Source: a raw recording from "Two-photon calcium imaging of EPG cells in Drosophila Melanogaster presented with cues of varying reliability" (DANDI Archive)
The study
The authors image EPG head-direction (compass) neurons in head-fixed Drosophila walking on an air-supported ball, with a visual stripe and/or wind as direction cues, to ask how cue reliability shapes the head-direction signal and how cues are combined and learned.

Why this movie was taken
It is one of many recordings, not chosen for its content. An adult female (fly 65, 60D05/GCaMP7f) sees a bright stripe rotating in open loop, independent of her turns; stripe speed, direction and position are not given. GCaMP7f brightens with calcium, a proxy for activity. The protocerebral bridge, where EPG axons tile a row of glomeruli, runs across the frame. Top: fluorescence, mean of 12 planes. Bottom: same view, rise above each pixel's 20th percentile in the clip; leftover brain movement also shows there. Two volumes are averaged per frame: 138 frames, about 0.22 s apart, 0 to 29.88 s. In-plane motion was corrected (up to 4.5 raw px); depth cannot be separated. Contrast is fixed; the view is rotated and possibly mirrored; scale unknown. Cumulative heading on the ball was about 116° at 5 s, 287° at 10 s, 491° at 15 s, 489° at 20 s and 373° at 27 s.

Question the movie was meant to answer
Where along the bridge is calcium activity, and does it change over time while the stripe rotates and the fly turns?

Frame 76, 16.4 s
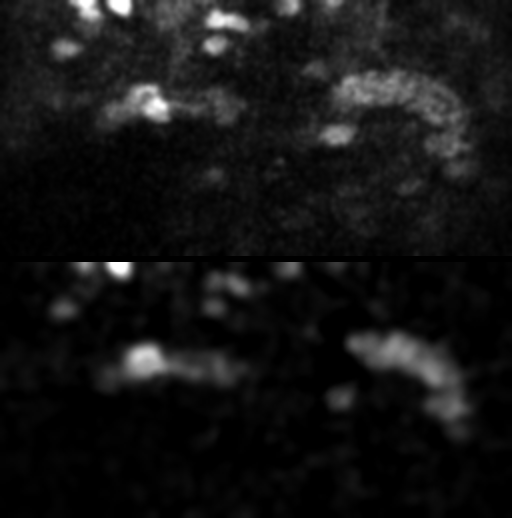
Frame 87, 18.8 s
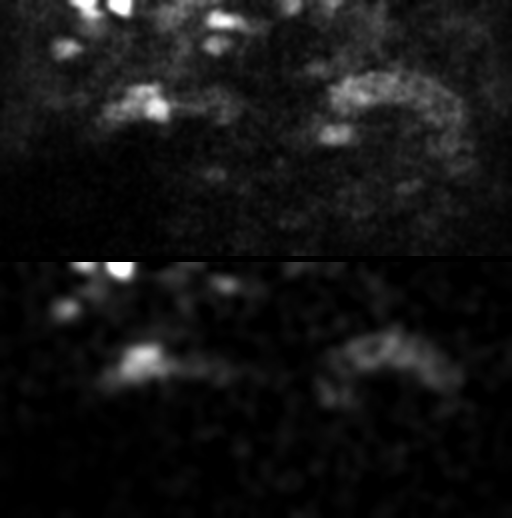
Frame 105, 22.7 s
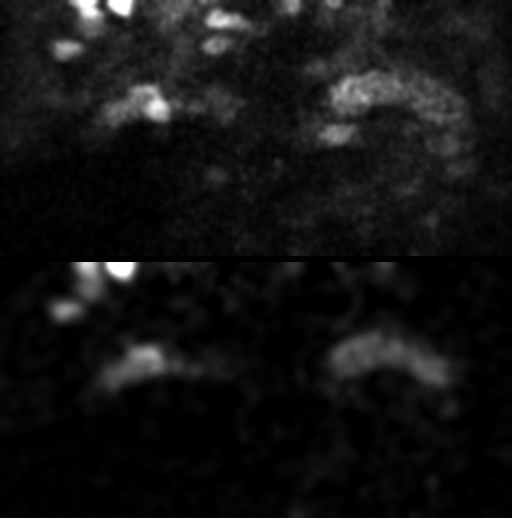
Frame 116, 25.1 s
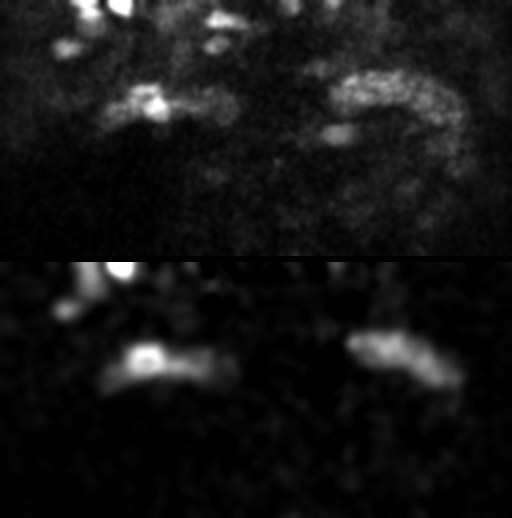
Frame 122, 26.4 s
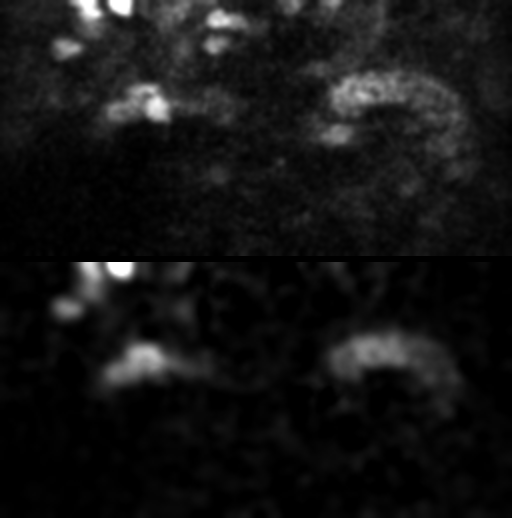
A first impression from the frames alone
Bump strength appears tied to rocking phase: stronger when outward, weaker when inward, in both copies. Seen: outward states at 16.1-16.4, 17.9, 19.6 and 25.1-25.5 s look bright in both halves; inward states at 18.8, 22.0, about 24.3, 26.4 and 29.9 s look dimmer. The notes treat the 24-25 s drop and surge as a separate event, but it could be the largest example of a cyclic pattern. Inference: if the stripe adds a rotating input to a self-sustained bump, strength should peak when the two align and dip when they oppose, while displacement should peak a quarter cycle away. If strength and displacement truly peak together, a simple sum fails and uneven visual drive, such as a stripe visible over only part of the arena, becomes likelier.

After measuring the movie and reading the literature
Compass glow pulses at a circling stripe's rate
In 3 of 3 other flies, and more weakly in this one, the total glow of the compass neurons pulsed about every 1.9 seconds, probably paced by the circling stripe, but the height of the activity peak did not pulse at that rate, so the claim that the signal itself gets stronger is only partly borne out.

EPG compass neurons hold a bump of activity in each half of the protocerebral bridge. The reader saw, in fly 65 after 15 s, that the bump is stronger when it rocks outward, in both copies.

What stands against this comes first. Stripe position is not in the files, so the decisive test could not be run. With a von Mises fit, peak height rises with outward position in the right half only (r 0.55-0.74; left -0.24 to 0.11). At the stripe-like rate, peak height is modulated in 0 of 5 open-loop recordings. A free search for the 1.9 s rhythm in this half-clip fails against noise. The position-strength correlation varies in sign across windows and flies.

What is seen: left-half total signal follows position under every normalisation (r about 0.7, falling to 0.65-0.68 without the 25 s surge), and the halves move together. So the observation is partly confirmed, as total signal rather than bump height.

The rhythm itself is better supported by other animals. Total signal pulses at 0.525-0.530 Hz in 3 of 3 other flies and weakly in fly 65, not in the one wind movie. Three of five open-loop recordings share a phase within 12 deg; fly 68 is half a cycle away and the second file of fly 65 differs. Four of five share the axis along which two groups of positions alternate. I infer, without having the stimulus, that the stripe sets this beat. About 189 deg/s lies between two speeds in the protocol.

Much of the pulsing may be readout. Bump position alone accounts for most of the stripe-rate amplitude in flies 68, 62 and 64 (19-46% left) but less in fly 65 (70% left). Bump width changes in 3 of 4 flies.

The reader's mechanism is untested. Zero lag (-9 deg, 7 cycles, one fly) does not rule out a simple sum, because total over two antiphase groups falls on their axis anyway. Turning may contribute in fly 65.

Could processing have made it? Averaging 12 planes mixes depth with position and could create position-dependent totals. Averaging two volumes slightly smooths a 1.9 s rhythm but does not create one. The percentile baseline and fixed contrast cannot give equal frequencies across files; I used the top panel. Each open-loop clip is a whole file, so selection of a stretch is not an issue, though fly 65 was analysed after 15.4 s because the bump was weak before.

Nearest paper opened: PMC12321575, whose extended figure on this protocol I could not see. Left as possibly new is within-cycle change in total signal and width, at low probability.

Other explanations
Position-dependent readout (gain, focus, how much of each half is in the planes): now the leading account of the strength part in flies 68, 62 and 64, about 50% as the main cause there. In fly 65 main it leaves 70%, and the constant-amplitude refit gives the opposite sign, so about 30%. Depth motion cannot be separated.

Fly's own turning: heading alternates at about 2 s over 18-25 s in the main movie; bump and heading steps correlate at -0.89 (0.4 s lag, 10 steps), but other lags give +0.7. Heading over 15-27 s has R2 0.34 at the alias of 0.5255 Hz and a peak of 0.50 at 0.45 Hz, so turning may contribute in fly 65. Flies 62 and 64 show 0.01-0.10 there. About 20% as main cause in fly 65, 5% in flies 62 and 64; fly 68 heading was not tested.

Turn-speed gain: strength does not rise with |turn| after 14.5 s (r -0.58 to 0.25, 1 Hz heading). About 5%.

Stripe light in the detector or other instrument beat: dark area at most 1.5% of mean, 0.65 against 29.8 raw units in fly 64, at another phase. It does have its own 0.522 Hz peak there (R2 0.28), so a small leak is possible. Under 3% as cause.

Self-sustained bump plus rotating input (simple sum): predicts a quarter-cycle lag; measured -9 deg in one fly. Not excluded: total over two antiphase groups falls on their axis whatever the mechanism, peak height is not modulated at this rate, and a twice-rate height signal in fly 64 (1.052 Hz, R2 0.46) is unexplained.

Chance fluctuation in fly 65: fits the free-frequency test; about 15%.

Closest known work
Nearest, PMC12321575 (opened, passages): same data and protocol; bump width falls and amplitude rises with cue brightness across blocks, and open-loop responses are in an extended figure I could not see. Left as possibly new: total signal and width changing within each stripe cycle while peak height does not.
PMC9729112 (opened, passages): EPG cells under an open-loop bar at about 18 deg/s; one amplitude value per cue cycle, and amplitude rising with rotational speed; cue taken as unseen at 150-210 deg. Differs: about ten times slower, no within-cycle strength in the passages read.
PMC5440168 (opened, passages): E-PG bump amplitude, but not half-width, varies with angular velocity. Differs: the fly's turns, not stripe phase.
PMC12724720 (opened, passages): head-direction plasticity; nothing on fast open-loop stripes in the passages returned.
PMC11365315 and PMC13450861 (not opened; abstracts seen): ring-attractor models of cue integration and uncertainty.

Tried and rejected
"Bump strength" as peak height: rejected at the stripe rate, 0 of 5 recordings, and in the left half of the main movie. Free-frequency periodicity in the main half-clip: not significant. Population-vector amplitude: no stripe-rate peak in flies 62 and 64; twice-rate peak in fly 64. Right-half population-vector phase: wraps falsely when the bump is weak. Turn speed as driver: no positive relation. Windowed position-strength correlation across movies: sign and size vary (main -0.11, -0.37, 0.67; second fly-65 file 0.83, 0.56, -0.32; fly 68 -0.07 to 0.18), so the position-strength coupling itself does not replicate as a rule. Fly 68, first 8.5 s: strength phase 6±61 but normalised brightest positions -141±19, the opposite sign. Raw peak coupling in the main movie r=0.13 without the surge. Searches for the known remapping papers returned nothing relevant. First script failed on an import.

